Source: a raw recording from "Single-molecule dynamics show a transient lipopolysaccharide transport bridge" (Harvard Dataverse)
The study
The authors film single dye-labelled subunits (LptA, B, C, D or E) of the machine that carries LPS from the inner to the outer membrane, in bacteria inferred to be live Escherichia coli, to follow their movement and spot lifetimes.

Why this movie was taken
It is one of many raw recordings, made at 0.1 s per frame for tracking each subunit. Cells are untreated; no stimulus is recorded. Yellow to white: labelled LptA, the periplasmic subunit (tag and dye unknown), in TIRF, which lights only the cell side next to the coverslip. Blue: cell bodies from one inverted phase-contrast still taken about 16 s earlier and repeated in every frame, so it cannot show change and may be slightly offset. The movie is the first 150 frames (0 to 15.2 s) of a 400-frame, 41 s recording; a spot-rich 30.7 µm square, 0.080 µm per pixel. Smoothed, static background subtracted, fixed contrast; brightest objects saturate; no bleach or drift correction. Spots are diffraction-limited, can vanish by bleaching, blinking or leaving the lit zone, and some may be dye on the glass.

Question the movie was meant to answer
How do individual LptA spots behave over time in untreated cells: where are they, do they move, and how long do they stay visible?

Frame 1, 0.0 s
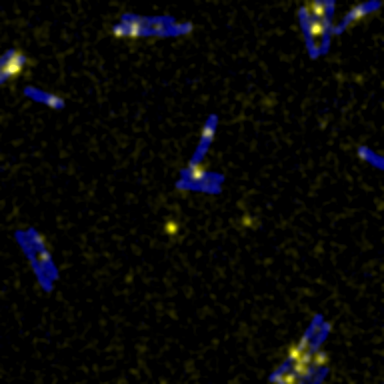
These rod-shaped, Gram-negative cells, inferred to be E. coli, are untreated and must keep supplying LPS to the outer leaflet of their outer membrane. In work on E. coli, LptB2FG uses ATP to extract LPS from the inner membrane and passes it through LptC to LptA, whose β-jellyroll folds are thought to join end to end as a bridge across the periplasm to LptD/E. A labelled LptA could therefore be diffusing freely in the periplasm, or be held in a bridge anchored in both membranes. Motion and lifetime of single spots should help separate these states, because a bridged LptA should move much less than a free one.

At the start, most cells show only one or a few discrete LptA spots, some mid-body and some near a pole, while the crowded group near the lower edge holds several. Spots this compact in a 0.1 s exposure suggest slow or held LptA, since free periplasmic protein would probably blur out. The brightest may contain several molecules. Sparse spots probably reflect sparse labelling and the thin illuminated layer, not LptA abundance. A bright spot away from any cell is probably dye on the glass, a useful immobile comparison. One frame cannot show movement or lifetime.

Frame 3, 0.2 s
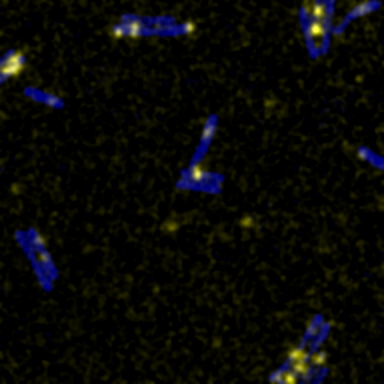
Two LptA populations may already be separating: one held in place for at least 0.2 s, the other changing from one exposure to the next. Spots at the tip and mid-body of the upper cell group, in the V-shaped pair and where the central cells meet stay within about a spot width, as expected of LptA caught in a bridge, although three exposures cannot exclude slow diffusion.

By 0.1 s one pole of the upper group gains a compact LptA spot that persists at 0.2 s. A mobile molecule may have been captured there, or entered the lit zone, or its dye may have left a dark state. The curved cell beside the V-shaped pair loses its compact spot, leaving weak, spread signal, possibly LptA released or moving faster.

The presumed glass-bound spot stays put but dims sharply between 0.1 and 0.2 s, so a dye can fade without any bridge falling apart. Disappearance alone therefore cannot time LptA release.

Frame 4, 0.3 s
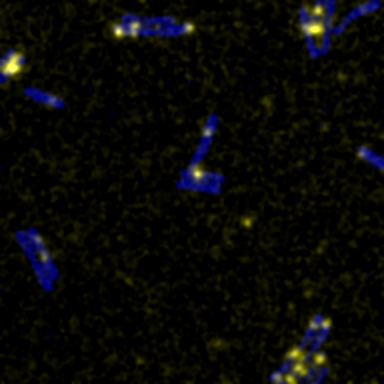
LptA becomes detectable as compact spots at new sites while most of the held population stays put. In the two parallel cells above the crowded lower group, a spot appears near the upper end of each within one exposure. One of these cells had only weak haze there at 0.2 s and the other had no clear spot. A free periplasmic protein could cross much of a cell in 0.1 s, so these may be mobile LptA molecules slowing or binding, but dyes leaving a dark state or LptA entering the lit zone would look the same. Their persistence will be the test.

In the V-shaped pair, LptA signal now extends from the bright spot into the neighbouring arm, more likely an additional molecule than movement, since the original spot remains. The spots in the upper group and at the central junction have held position for 0.3 s, strengthening the case for restrained LptA. The curved cell's diffuse signal weakens further, with no compact spot returning.

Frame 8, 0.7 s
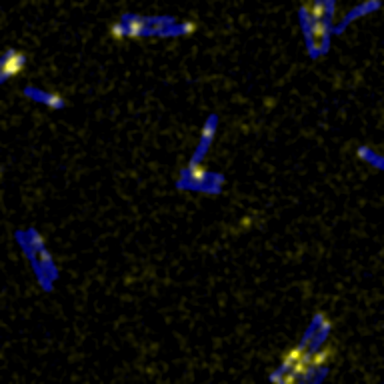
The two LptA spots that appeared at 0.3 s at the ends of the parallel cells now part ways. One is gone by 0.4 s, while its neighbour stays near the same pole through 0.7 s, though fainter. The brief one is what a short pause or failed docking by mobile LptA might look like, but a blink or bleach would look the same. The lasting one fits capture, possibly in a bridge.

The V-shaped pair loses much of its LptA signal. Its bright spot dims and resolves into two neighbouring signals at 0.4 to 0.5 s, then the one on the outer arm fades, leaving a weaker spot between the arms. This supports several labelled molecules there, lost one after another by bleaching or release.

In the short cell at the left, LptA signal near one end strengthens from 0.4 s and stays, probably a molecule arriving or a dye recovering. LptA in the upper group and at the central junction remains held for 0.7 s, moving no more than the presumed glass-bound dye.

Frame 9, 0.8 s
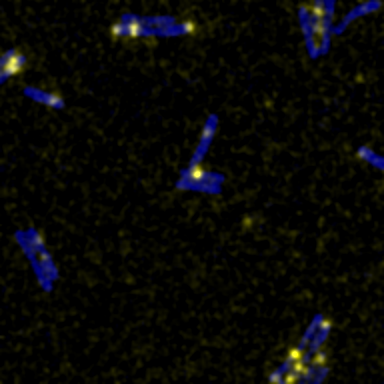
LptA at the pole of the right-hand parallel cell appears to have stayed bound rather than leaving: its spot brightens again at 0.8 s in the same place it occupied, more faintly, at 0.7 s. A molecule that had been released would be unlikely to return to the same place within one exposure, so the earlier fading was probably dye flicker or a small change in height within the thin lit layer. A second LptA arriving nearby cannot be excluded. With about 0.5 s of persistence, this molecule is a better candidate for capture in a bridge, though binding to a single membrane partner would look the same.

In the V-shaped pair, the LptA signal between the arms weakens into haze, a one-frame change that could still be flicker. LptA in the upper group, at the central junction and in most of the crowded group holds position, so little exchange is visible over this 0.1 s.

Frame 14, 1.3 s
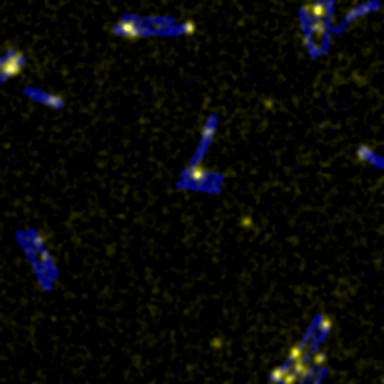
LptA at one end of the upper group is changing position, while most of the held molecules stay in place. The mid-body LptA brightens at 0.9 s while shifting toward the near pole, and by 1.3 s a compact signal sits about 0.6 µm from where it was at 0.7 s. It passes through places in between, which favours a molecule sliding while attached to one membrane over release and distant recapture, although overlapping molecules lighting in turn could look similar. A weaker neighbour stays behind at mid-body. The LptA nearest the tip moves about 0.3 µm outward by 0.9 s, then is lost between 1.1 and 1.3 s.

In the V-shaped pair, LptA between the arms becomes compact and bright from 0.9 to 1.1 s, then weakens again. Brief docking by a mobile LptA would look like this, but so would dye flicker.

The polar LptA in the right-hand of the two parallel cells above the crowded group has now stayed for about 1 s, and LptA at the central junction for 1.3 s, strengthening the case for stable binding. A spot that appears away from any cell at 1.1 s and is still there at 1.3 s is probably dye on the glass, so sudden appearance alone does not prove capture.

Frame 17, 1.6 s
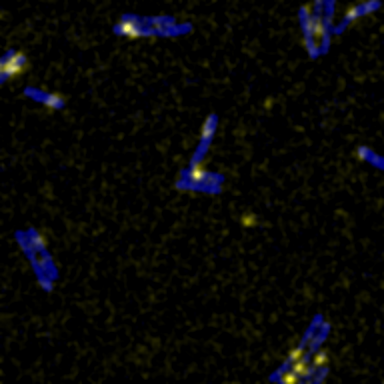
LptA leaves the held state, or its dye goes dark, at several sites at once, while the central junction and the opposite end of the upper group keep theirs. In the right-hand parallel cell above the crowded group, the polar LptA holds until 1.4 s, stretches by roughly half a micrometre toward the neighbouring cell's pole at 1.5 s, then is gone by 1.6 s. That ends a stay of about 1.2 s. The stretching just before loss could be LptA coming loose and sliding along the pole. But a similar stretch at 1.2 s was followed by a compact spot at the old place, so a second molecule beside it is at least as likely.

LptA at the far pole of the upper group and the brighter LptA between the V's arms instead fade over two exposures without moving, as does a spot in the crowded group. In the left parallel pair, a dim mid-body LptA steady since the start drops out within one exposure at 1.4 s, as a single molecule would. A presumed glass-bound dye also vanishes by 1.5 s, so bleaching could explain these losses.

In the curved cell, LptA becomes compact by 1.5 s and stays at 1.6 s, possibly a new capture.

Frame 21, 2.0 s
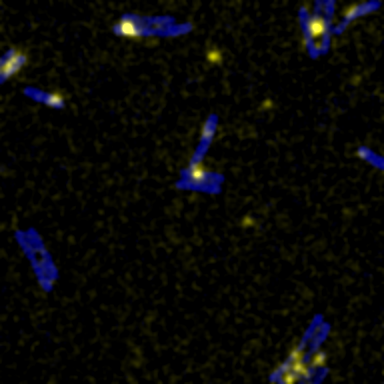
LptA, or its dye, returns between the arms of the V-shaped pair, within about 0.2 µm of where signal sat at the start and at 0.9 to 1.1 s. The haze there sharpens by 1.8 s and brightens over the next two exposures to the strongest signal so far at that spot. Recurrence so close together makes a long-held LptA whose dye flickers, or a site that repeatedly captures LptA, more likely than the chance docking suggested earlier. A stepwise rise could mean more than one molecule, and because the spot falls between the cell outlines, dye on the glass is also possible.

In the upper group, the near-pole LptA brightens sharply at 1.8 s without moving and stays bright, consistent with another molecule joining it or dye recovery. In the crowded group, an extra spot appears near the lower-left pole at 1.8 s and is gone by 2.0 s, perhaps a brief stop by mobile LptA. The left parallel pair loses its remaining LptA, near one end, by 1.9 s. The curved cell's LptA dims slightly but stays in place at 2.0 s, as expected of a held molecule. LptA at the central junction also remains held.

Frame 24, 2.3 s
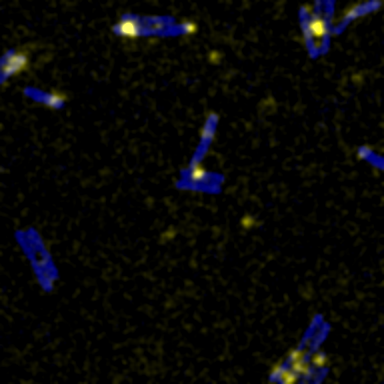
A pole of the upper group regains a compact LptA spot, apparently where LptA faded about 0.7 s ago. It is faint at 2.2 s and bright at 2.3 s, as expected if LptA was captured, or a dye left its dark state, partway through an exposure. No approaching spot is visible, although freely diffusing LptA could be too blurred to see. If this is the same site, the earlier fading may have been a long dark state rather than release. Recapture at the pole would look the same.

In the crowded group, the lower-left pole that lit briefly at 1.8 s lights again at 2.2 s and has already dropped by half at 2.3 s, so this looks like another short stop or a blink rather than lasting capture. The curved cell's LptA stays in place at reduced brightness, now for about 0.9 s.

LptA at the central junction, now held for 2.3 s, between the V's arms and at the opposite end of the upper group stays in place. A presumed glass-bound dye dims without moving while the junction stays bright, so local dye loss or flicker explains this better than a field-wide focus change.

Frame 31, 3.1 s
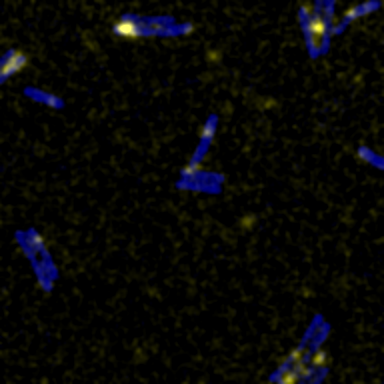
LptA at the central junction leaves its held state or its dye goes dark after about 2.9 s in place. The signal stays bright through 2.9 s, then collapses over the next two exposures. The abrupt loss fits one molecule, or very few, unbinding or bleaching. Weak signal remains at 3.1 s, displaced roughly 0.7 µm toward the neighbouring cell's pole. It could be LptA that came loose and slid, but a dimmer LptA previously hidden by the bright one is equally plausible.

The far-pole LptA of the upper group, regained at 2.3 s, keeps its place until 2.4 s. At 2.6 to 2.8 s the signal lies about 0.7 µm further into the cell, then only faint flickers follow at the pole. That is what a briefly docked molecule coming free would do, though a different LptA could have lit up instead. The short cell dims, and the crowded group's lower-left pole loses its signal. LptA midway along the slim central cell, in place since the first frame, shows no change in level. In the left parallel pair, LptA returns from about 2.7 s to the end that went dark at 1.9 s, a dye recovery or a new capture at the same site. The curved cell's LptA remains held.

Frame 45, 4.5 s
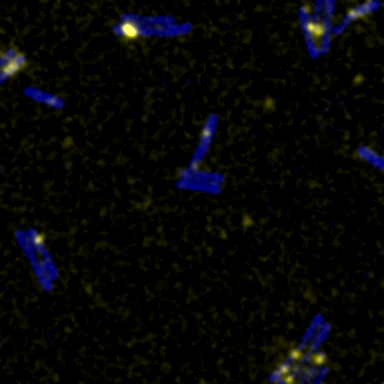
LptA is now seen moving, not only appearing and vanishing. In the crowded group's lower-left cell, a compact spot lights at 3.8 s and wanders through 4.5 s, shifting about 0.2 µm per exposure and staying within a micrometre, while its neighbours hold still. That is too slow for LptA free in the periplasm and fits a molecule attached to one membrane partner.

Other LptA is held. The slim cell's spot keeps its place and brightness, as it has since the start. At one end of the left parallel pair, LptA in place since about 2.8 s brightens at 4.0 s and stays bright, as if a second molecule joined it. The curved cell's LptA instead disappears within one exposure at 4.6 s, just after this view; it had stayed since about 1.4 s and is still bright at 4.5 s.

At the central junction, the original LptA stays dark, but a bright spot appears at 4.3 s and is gone by 4.5 s. It lies close to the displaced signal seen at 3.1 s, by the neighbouring cell's pole. Recurrence there weakens the idea that the original LptA slid away. A second LptA that blinks, or a site that captures LptA repeatedly, is at least as likely. LptA between the V's arms fades to haze by 3.8 s, then returns and spreads toward one arm, suggesting more than one molecule.

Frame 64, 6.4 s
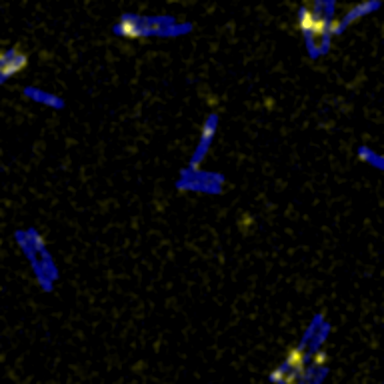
LptA builds up at the V-shaped pair. Between the arms, the haze sharpens into one compact spot by 4.8 s. A second spot about 0.8 µm away on the outer arm is clear by 5.2 s, and from 5.8 s more signal appears further along that arm, so that the outer arm is the brighter by 6.4 s. Because the first spot stays put, capture of further LptA or dye recovery explains this better than one molecule hopping.

Mobile LptA continues. In the crowded group's lower-left cell, the wandering spot can be followed to 5.2 s, about 1.4 s in all. In the right-edge cell, LptA seen inside the cell at 4.3 s shifts about 0.8 µm along it by 4.9 s, then stays there until about 5.6 s, as if a mobile molecule had been caught.

In the left parallel pair, the brighter of two LptA levels is lost at 5.3 s after about 1.3 s, and a weaker signal stays in the same place. The upper group's near-pole LptA drops within one exposure at 5.6 s, probably losing a molecule that joined at 1.8 s. The curved cell's LptA is gone from 4.6 s apart from one flash at 5.4 s. The slim cell's LptA persists, now over 6 s since the start and still at constant brightness. Brief stops continue: the short cell's pole at 5.3 to 5.4 s, and both upper poles in the crowded group at 5.6 to 6.0 s.

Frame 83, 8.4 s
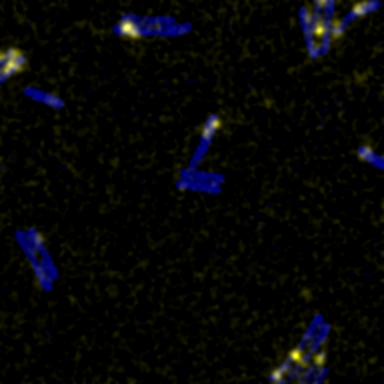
LptA gains a second site in the slim central cell while the long-held molecule persists. A compact spot at the free pole appears within one exposure at 7.4 s and remains at 8.4 s, about 0.9 µm from the original LptA, whose brightness does not change. Two coexisting spots favour capture of another LptA or dye recovery over one molecule sliding to the pole. If it is the same molecule throughout, the original has stayed since the first frame, over 8 s, as expected of LptA in a stable bridge.

In the crowded group, a long-held LptA near the lower edge disappears by 7.2 s. It had been bright from the start, fell to about 60% near 4.6 s and then to nothing, as two molecules sharing one spot and lost one at a time would do. Nearby, signal at the lower-left pole is lost at the same time and returns at 8.3 s.

In the V-shaped pair, LptA on the outer arm flickers, then fades by 8.4 s, while LptA between the arms persists, so the two are lost independently. The curved cell gains LptA at its end nearest the V from about 6.4 s and a second, about 2 µm further along, from 7.6 s; both stay. In the left-edge group, LptA concentrates into one bright spot at 7.1 s that is still there at 8.4 s. LptA in the upper group and at two crowded-group sites remains restrained.

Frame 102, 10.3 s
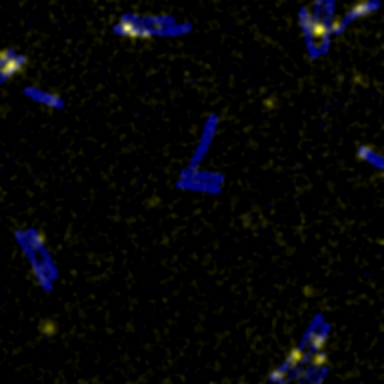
LptA in the slim central cell leaves its held state or goes dark, one site at a time. At the free pole, LptA dims at 8.7 s and is gone by 8.9 s after about 1.3 s, while the original LptA beside it stays in place through 10.0 s and disappears by 10.2 s. If that was one molecule throughout, it stayed about 10 s from the first frame, and the loss in a single step at constant brightness fits one. That is what a stable bridge would do; bleaching could have ended the stay, and it began before filming, so 10 s is a minimum.

In the right-hand of the two parallel cells above the crowded group, LptA appears at 8.5 to 8.6 s, more than a micrometre from the pole where LptA stood earlier, and persists, probably a new capture. The upper group gains a second spot at 9.3 s, about 1.6 µm from the bright near-pole one, which weakens after 10.0 s. Shorter stays continue: LptA lights the upper group's far pole at 9.1, 9.4 to 9.7 and 10.2 s, and a mid-body site in the short cell at 9.2 to 9.7 s.

LptA between the V's arms brightens and dims repeatedly without moving. A presumed glass-bound dye fluctuates too, so dye flicker can explain this without release and recapture. LptA near the upper group's other pole remains held.

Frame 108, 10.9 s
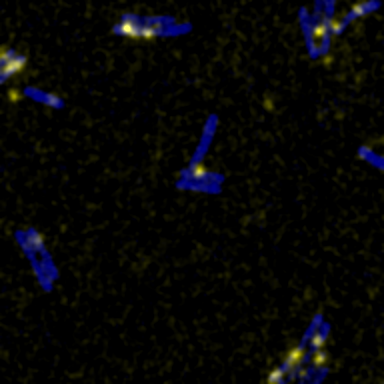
LptA signal reappears at the central junction, where the slim cell's pole meets its neighbour. Weak signal flickers about half a micrometre away at 10.4 s and is lost by 10.6 s; then a spot becomes compact and bright by 10.8 s and remains at 10.9 s. It sits about 0.2 µm from where LptA was held until 2.9 s and is about a quarter dimmer, while other held spots have not shifted. A different LptA captured close by is therefore more likely than the first one recovering from a long dark state, although a small change in attachment cannot be excluded. The touching cells cannot be told apart here, and two bright exposures do not yet show stable binding.

In the upper group, the second spot, about 1.6 µm from the bright near-pole one, returns at full strength at 10.6 s after weakening since 10.0 s, and persists, while the near-pole spot stays. A hop between them is therefore unlikely; dye recovery or recapture at that site fits better. LptA on the V's outer arm appears only briefly, around 10.4 to 10.5 s.

LptA between the V's arms and at the crowded-group sites remains held. Off-cell, one probable glass-bound dye vanishes by 10.4 s and another appears by 10.8 s, so dye switching alone could mimic these events.

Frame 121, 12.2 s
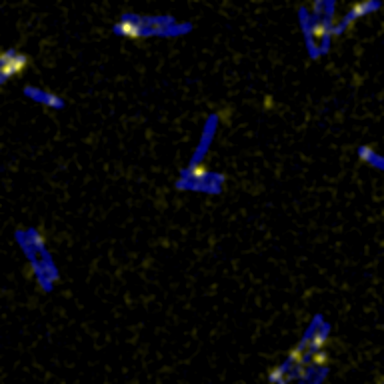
LptA at the central junction now looks held rather than briefly paused: its spot stays within about a spot width from 10.9 to 12.2 s, a stay of about 1.4 s since it reappeared. That is long enough to suggest a bridge, although binding to one membrane partner, or a dye on the glass, remains possible.

The upper group's second LptA weakens by 11.3 s and is gone by 11.8 s, while its near-pole neighbour stays bright, so the two are lost independently. The curved cell likewise loses LptA at its end nearest the V-shaped pair between 11.6 and 11.8 s but keeps its other spot. In the crowded group, one LptA dims in place by 12.2 s. An off-cell dye beside the short cell also vanishes abruptly between 11.8 and 12.0 s, so bleaching could explain these losses without bridges breaking.

LptA signal strengthens in the left-edge group and at the right-edge cell's pole by 12.0 s, probably through new captures or dye recovery.

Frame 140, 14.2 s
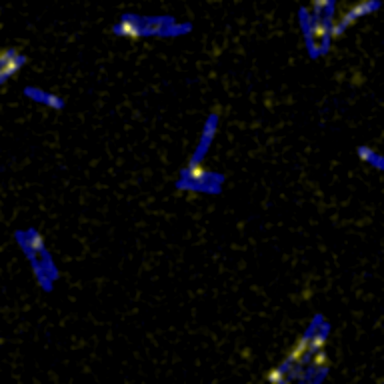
LptA at the central junction changes rather than simply persisting. From 10.8 s to 13.2 s the spot keeps its place, dimming slightly after 12.3 s. At 13.3 s it becomes about half as bright again within one exposure and its centre moves by roughly 0.13 µm, then it stays there through 14.2 s. Dye flicker on one fixed molecule would not move the spot, so another LptA binding close by, or the held molecule shifting to a new attachment, is more likely.

The left-edge group loses much of its clustered LptA signal between 12.8 and 13.3 s, then shows one compact spot from 13.8 s. Some molecules there probably unbound or bleached, followed by recapture or dye recovery.

Very short stays recur at cell ends. LptA is bright at the upper group's far pole for two exposures, 13.5 to 13.6 s, and at one end of the short cell at 13.9 s only, which fits brief docking or blinking. By contrast, LptA near one end of the left parallel pair strengthens at 13.4 s, about 0.2 µm from the weak signal that has lasted there, and persists, as if a second molecule joined. The upper group's near-pole LptA and the crowded group's right-side spots remain restrained, while its lower-left pole brightens from 14.1 s.

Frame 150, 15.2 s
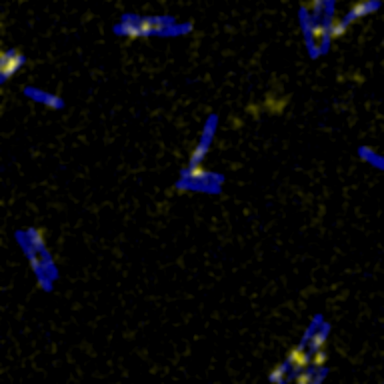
LptA at the central junction goes dark and then returns to the same place. The spot is bright at 14.4 s, dims at 14.5 s, is nearly gone from 14.7 to 14.9 s, then recovers partly by 15.0 s, within about 0.05 µm of where it has sat since 13.3 s. A held molecule whose dye blinks explains this most simply. Release and recapture of LptA at one site, or a dye on the glass, would look the same.

In the upper group, the near-pole LptA that has been bright since about 1.3 s drops away over 14.3 to 14.5 s. The weaker spot that remains is a neighbour about 0.7 µm nearer mid-body, which has been there throughout and does not change, so one site was lost while the other stayed bound. LptA at one end of the left parallel pair falls back to its weaker, older level at 14.7 s, and the right-edge cell's pole loses its spot by 15.2 s. Meanwhile the left-edge group keeps its compact spot, LptA concentrates in part of the crowded group, and the right-side spots there remain restrained. New signals midway along the upper group and in the slim cell strengthen only in the last exposure or two, too late to tell capture from a brief pause.

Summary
LptA is the periplasmic part of the LPS transport machine. In other work it joins LptB2FGC in the inner membrane to LptD/E in the outer membrane as a bridge (PMC7237710). In these untreated cells the visible LptA falls into two behaviours. Some is held: a right-side site in the crowded group kept one place and one brightness from 0.0 to 15.2 s, LptA in the slim cell stayed from the first frame to about 10.0 s and was lost in one step, central-junction LptA stayed until 2.9 s, and the curved cell's first LptA stayed from 1.4 to 4.5 s. Held spots moved no more than dye on the glass. Some is mobile: in the crowded group's lower-left cell a spot wandered from 3.8 to 5.2 s, about 0.24 µm per exposure, and in the right-edge cell LptA shifted about 0.8 µm between 4.3 and 4.9 s and then stopped.

Other LptA appeared for one or a few exposures, as at the upper group's far pole (2.2 to 2.4 s, 9.1 s, 13.5 to 13.6 s). Sites gained and lost signal independently, without a visible cell-wide change. Held LptA is probably bridged or bound to an immobile partner; slowly moving LptA is probably attached to one membrane partner only; brief spots are probably short binding or blinking.

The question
The movie answers this partly. It shows where clearly: LptA forms discrete spots at poles, mid-body and cell contacts (0.0 s). It shows movement partly: most lasting spots do not travel, but about a quarter of the spots in cells that could be followed for five exposures or more moved over 0.2 µm in 0.3 s. In a companion recording of inner-membrane LptC about three quarters did, although crowding there may inflate the figure. The slow movers therefore look more like membrane-attached LptA than free periplasmic protein, which would probably blur out. The 1.5 s stretch and 3.1 s displacement could still be different molecules. Visible times range from about 0.1 s to the whole 15 s, but these are not binding times. Some off-cell dyes also vanish (0.1 to 0.2 s; 11.9 to 12.0 s) while two last the whole movie, held spots blink (14.5 to 15.0 s), several spots lose brightness in steps, and static subtraction may weaken permanent spots.

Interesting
1. LptA signal returns close to earlier sites, but not always to the same one. At the central junction, spots at 0.0 to 2.9 s, 10.8 to 13.2 s and from 13.3 s are 0.1 to 0.2 µm apart, whereas the signal that went dark at 14.7 s came back in place. This suggests different LptA molecules captured near each other in the first case and dye blinking in the second. I am confident of the offsets, unsure whether bridges cluster there. Test: co-image LptD with LptA, compare with fixed cells, and check for dye on cell-free glass.

2. LptA switches between moving and held. In the right-edge cell it travelled about 0.8 µm, then stayed put for most of a second (4.9 to 5.6 s); in the upper group it shifted about 0.6 µm between 0.7 and 1.3 s and then held. It might be LptA riding on an inner-membrane complex until it docks with LptD/E. Confidence is moderate for the motion, low for the cause; neighbouring molecules could add apparent steps. Test: two-colour tracking of LptA with LptC, and an LptA mutant unable to bind LptD.

3. Several brief LptA stops occur at cell ends (short cell, 13.9 s; upper group, 13.5 to 13.6 s). Failed docking is possible, but so are blinking and a pole's curvature carrying LptA through the thin lit layer. Confidence is low. Test: map lifetimes along cells in three dimensions, and compare with a non-binding periplasmic protein and an LptA mutant unable to bridge.

